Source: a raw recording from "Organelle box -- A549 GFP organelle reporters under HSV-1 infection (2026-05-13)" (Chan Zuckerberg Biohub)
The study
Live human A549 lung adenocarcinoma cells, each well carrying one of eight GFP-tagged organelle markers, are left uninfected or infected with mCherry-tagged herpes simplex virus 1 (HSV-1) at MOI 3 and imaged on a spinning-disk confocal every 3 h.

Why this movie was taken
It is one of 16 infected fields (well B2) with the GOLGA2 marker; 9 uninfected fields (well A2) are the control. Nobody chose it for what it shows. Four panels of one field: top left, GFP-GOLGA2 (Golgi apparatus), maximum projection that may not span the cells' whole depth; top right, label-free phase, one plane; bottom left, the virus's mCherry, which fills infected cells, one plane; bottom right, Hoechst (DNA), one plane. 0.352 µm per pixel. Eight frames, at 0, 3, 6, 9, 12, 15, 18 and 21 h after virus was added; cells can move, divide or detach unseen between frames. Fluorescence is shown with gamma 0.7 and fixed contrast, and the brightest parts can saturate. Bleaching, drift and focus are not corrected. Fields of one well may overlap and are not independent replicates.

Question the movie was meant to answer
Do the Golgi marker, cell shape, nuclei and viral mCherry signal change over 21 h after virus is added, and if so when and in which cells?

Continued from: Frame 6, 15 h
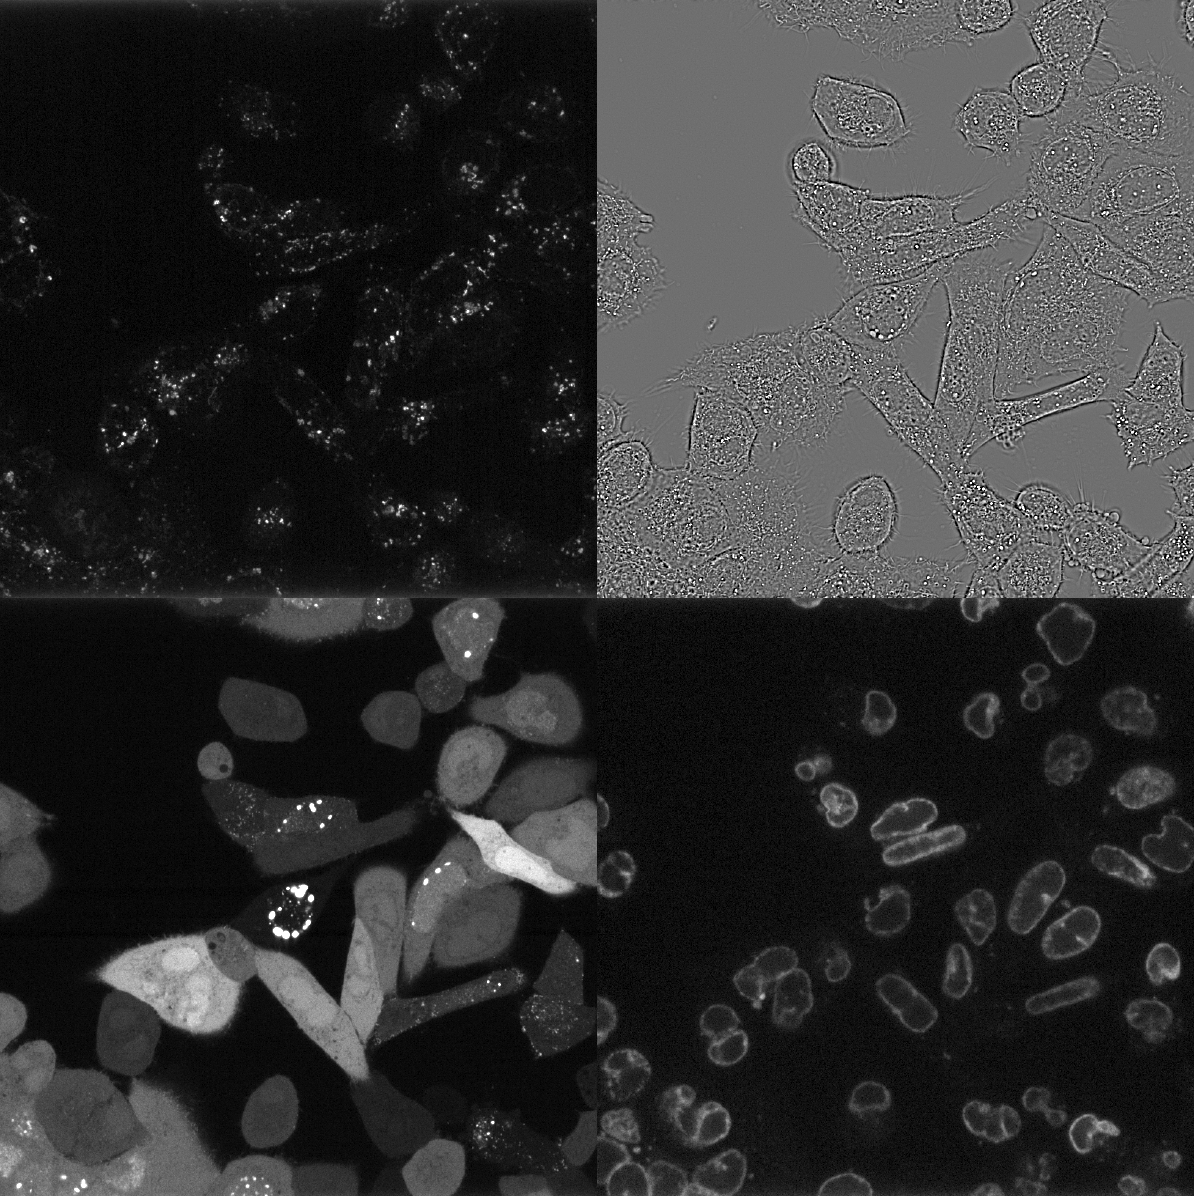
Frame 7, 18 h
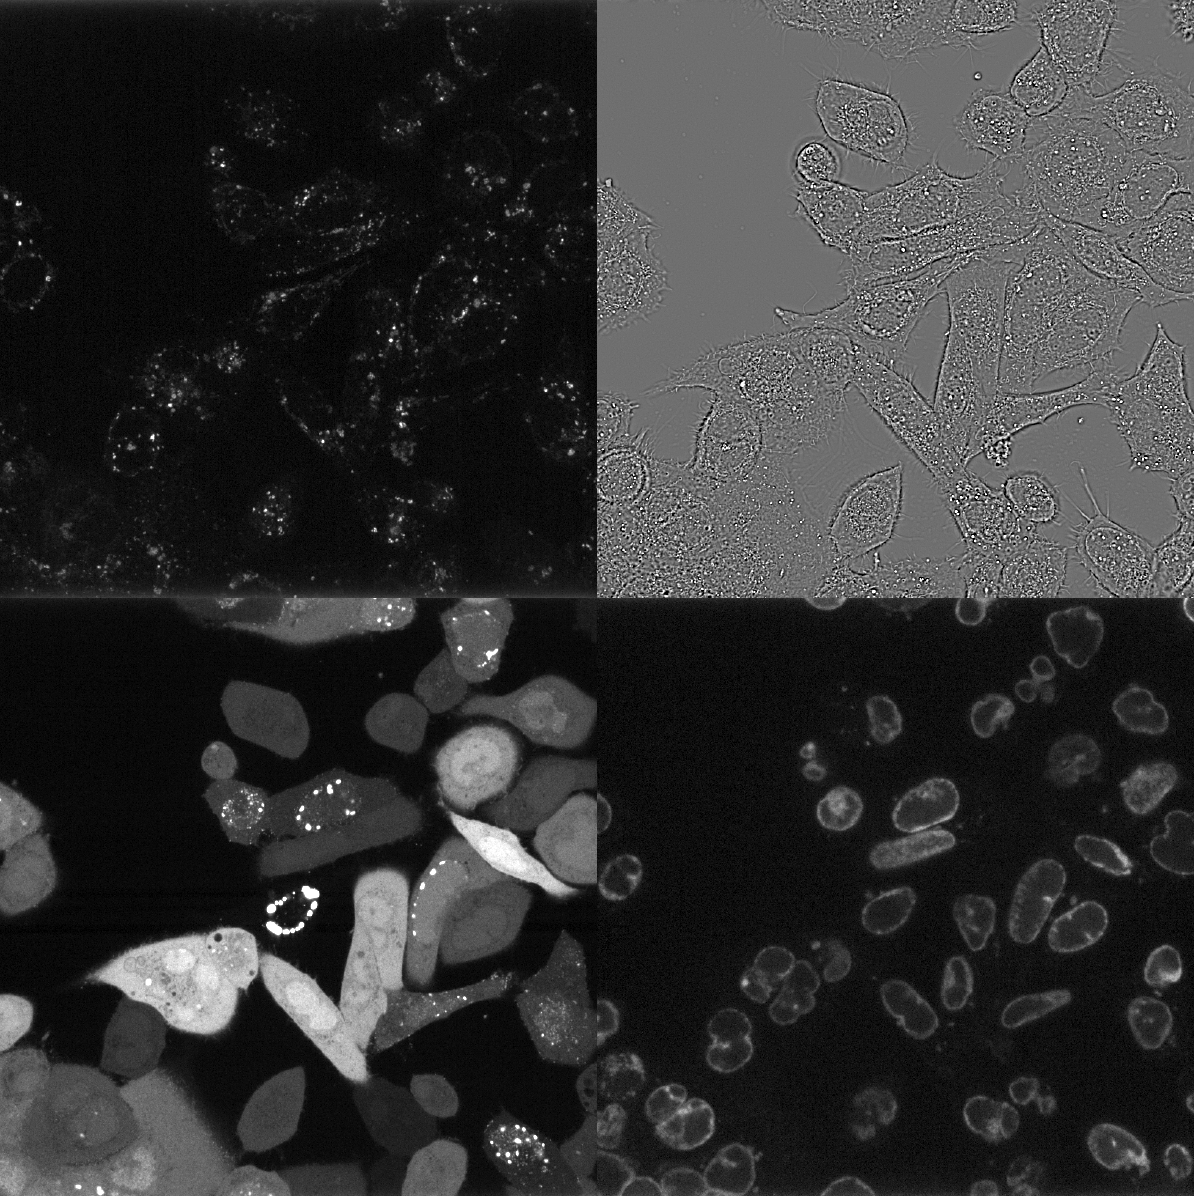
Infection is now reorganising cells more than recruiting them. In the central ring cell the inner puncta have largely gone, the beads at the nuclear edge have become larger and nearly continuous, and diffuse mCherry has fallen again, to about a fifth of its 12 h level, which supports concentration of reporter into them. The same shift is under way elsewhere: a neighbour with scattered puncta now has them gathered over its nucleus, the row of foci has lengthened, and the formerly blebbing lower-right cell holds many large foci. Other strong expressers stay diffuse, so this is one of at least two infection states.

The small cell touching the bright multinucleate cell has reached nearly its neighbour's mCherry level, and their boundary has faded. It keeps its own GOLGA2 cluster and vacuoles and was already brightening at 15 h, so a rise in its own expression is at least as likely as fusion.

The Golgi has dimmed further but is no more fragmented than at 15 h, so breakup has reached a plateau. Puncta lie right around the nucleus in several cells, including an upper-right and a lower-left cell as well as the left-edge one. This fits the loss of a single gathering point: late in HSV-1 infection of other cells the centrosome stops being the main microtubule organiser (PMC5850386). Most cells remain spread and attached, without widespread lysis.

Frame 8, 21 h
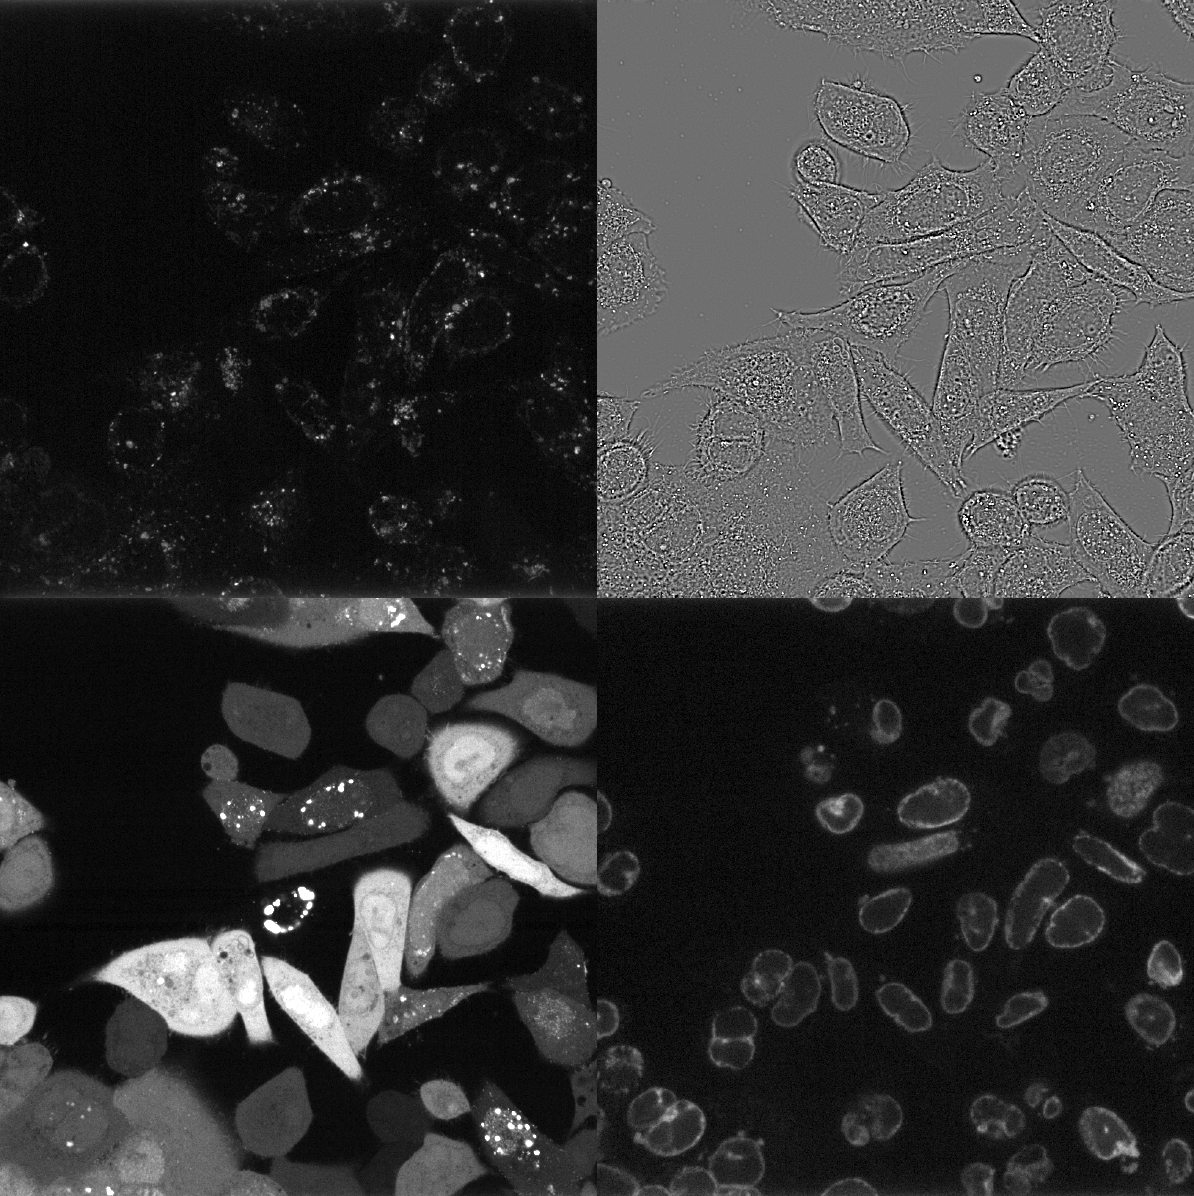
The Golgi stays fragmented, and its puncta now outline more of the hollow nuclei as near-complete rings: in the bead-ring cell, its neighbour above and a cell with only diffuse mCherry. That last case argues against bleed-through. The left-edge cell has held such a ring since 6 h, so this is a pattern spreading between cells rather than a new late step. The fragments have not moved measurably closer to the nucleus; they are spread around it instead of gathered on one side. Late in HSV-1 infection of other cells microtubules grow from dispersed cytoplasmic sites instead of the centrosome (PMC5850386), which could leave fragments without a single focus. No microtubule marker tests that here, and projection can make puncta above or below a nucleus seem to touch it.

mCherry condensation diverges: small puncta have been replaced by fewer large foci in one cell, and the ring persists, but the row of foci and an upper-right cell's beads are now smaller, dispersed puncta. The foci therefore rearrange, although in a single plane some may only have left focus, and rearrangement does not exclude aggregates.

The small cell beside the bright multinucleate one has elongated with its own nucleus and a clear boundary, so it has not fused, and its own rising expression explains its brightness.

One lower cell has rounded, yet most remain spread, and the sheet has respread further without widespread lysis.

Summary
HSV-1 takes over the nucleus to copy its DNA, and uses the secretory pathway to process glycoproteins and envelope particles. At 0–3 h the A549 cells divided and respread, and most kept a compact GOLGA2 cluster beside the nucleus. By 6 h a few cells expressed mCherry and some nuclei had begun to hollow, while others contracted without detectable reporter. From 9 to 12 h expression reached nearly every cell, though unevenly. Chromatin was pushed to a rim, probably by replication compartments, some neighbours probably fused, and many Golgi clusters broke into clumps, often after the nucleus had hollowed. At 12–15 h Golgi fragmentation reached its plateau and fragments spread around the nucleus, while contracted cells began to respread and slow starters brightened. From 15 to 21 h mCherry condensed into changing foci in some cells and stayed diffuse in others, and GOLGA2 puncta ringed more nuclei. Two uninfected fields showed none of this: their sheets kept closing and most Golgi stayed compact. Most infected cells remained attached, so extensive Golgi and nuclear remodelling did not require widespread lysis.

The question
Yes for this field: all four features change. mCherry is absent at 0–3 h, faint in a minority at 6 h and nearly universal by 12 h. Nuclear hollowing starts around 6 h in left-edge and upper-right cells and is common by 12 h. Bare substrate grows from about 22% of the field at 3 h to 32% at 9–12 h, then falls to 23% by 21 h, whereas uninfected sheets fill steadily. The share of GOLGA2 in large pieces falls from about 0.9 at 3 h to 0.5 at 9 h, 0.35 at 12 h and 0.2 from 15 h; uninfected Golgi stay near 0.9. The left-edge Golgi opens by 3 h and rings its nucleus by 6 h, ahead of the field. Dim cells can have hollow nuclei and dispersed Golgi, so reporter level is not a reliable guide. A second infected field of the same well follows the same course. Bleaching explains only a small part of the GOLGA2 dimming, because bright signal falls by nearly two thirds here and by no more than a sixth in uninfected fields. The control is a different well, however, and 3 h gaps and single planes limit exact order.

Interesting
1. Cells contract before reporter appears, then respread (from 6 h to 21 h). Early viral proteins may weaken adhesion temporarily; uninfected fields do not contract, but something else in the inoculum is possible. Sure of the sequence, fairly sure it follows virus addition. Compare UV-inactivated virus and virus-free inoculum, imaging every 10 min with a paxillin marker.

2. mCherry enters at least two states: in one central cell it becomes a beaded ring as diffuse signal falls by about four fifths (12–18 h), while strong neighbours stay diffuse. The foci could be assembly sites, condensates or aggregates; some fluorescent tags on the capsid protein VP26 make it aggregate in nuclei (PMC3432071), but the tagged protein is not known here. Sure of the redistribution, unsure of its identity. Identify the tagged protein, stain capsid and lamin, and use FRAP and correlative electron microscopy.

3. GOLGA2 fragments surround hollow nuclei, first in the left-edge cell at 6 h and in several cells by 18–21 h. Loss of the centrosome as the single microtubule organiser could release them (PMC5850386); transport to the nuclear surface is not shown, since their distance from it does not shrink. Fairly sure of the pattern in several cells, but projection may exaggerate contact. Take z-stacks with tubulin, centrosome and lamin labels, then inhibit dynein or depolymerise microtubules late in infection.

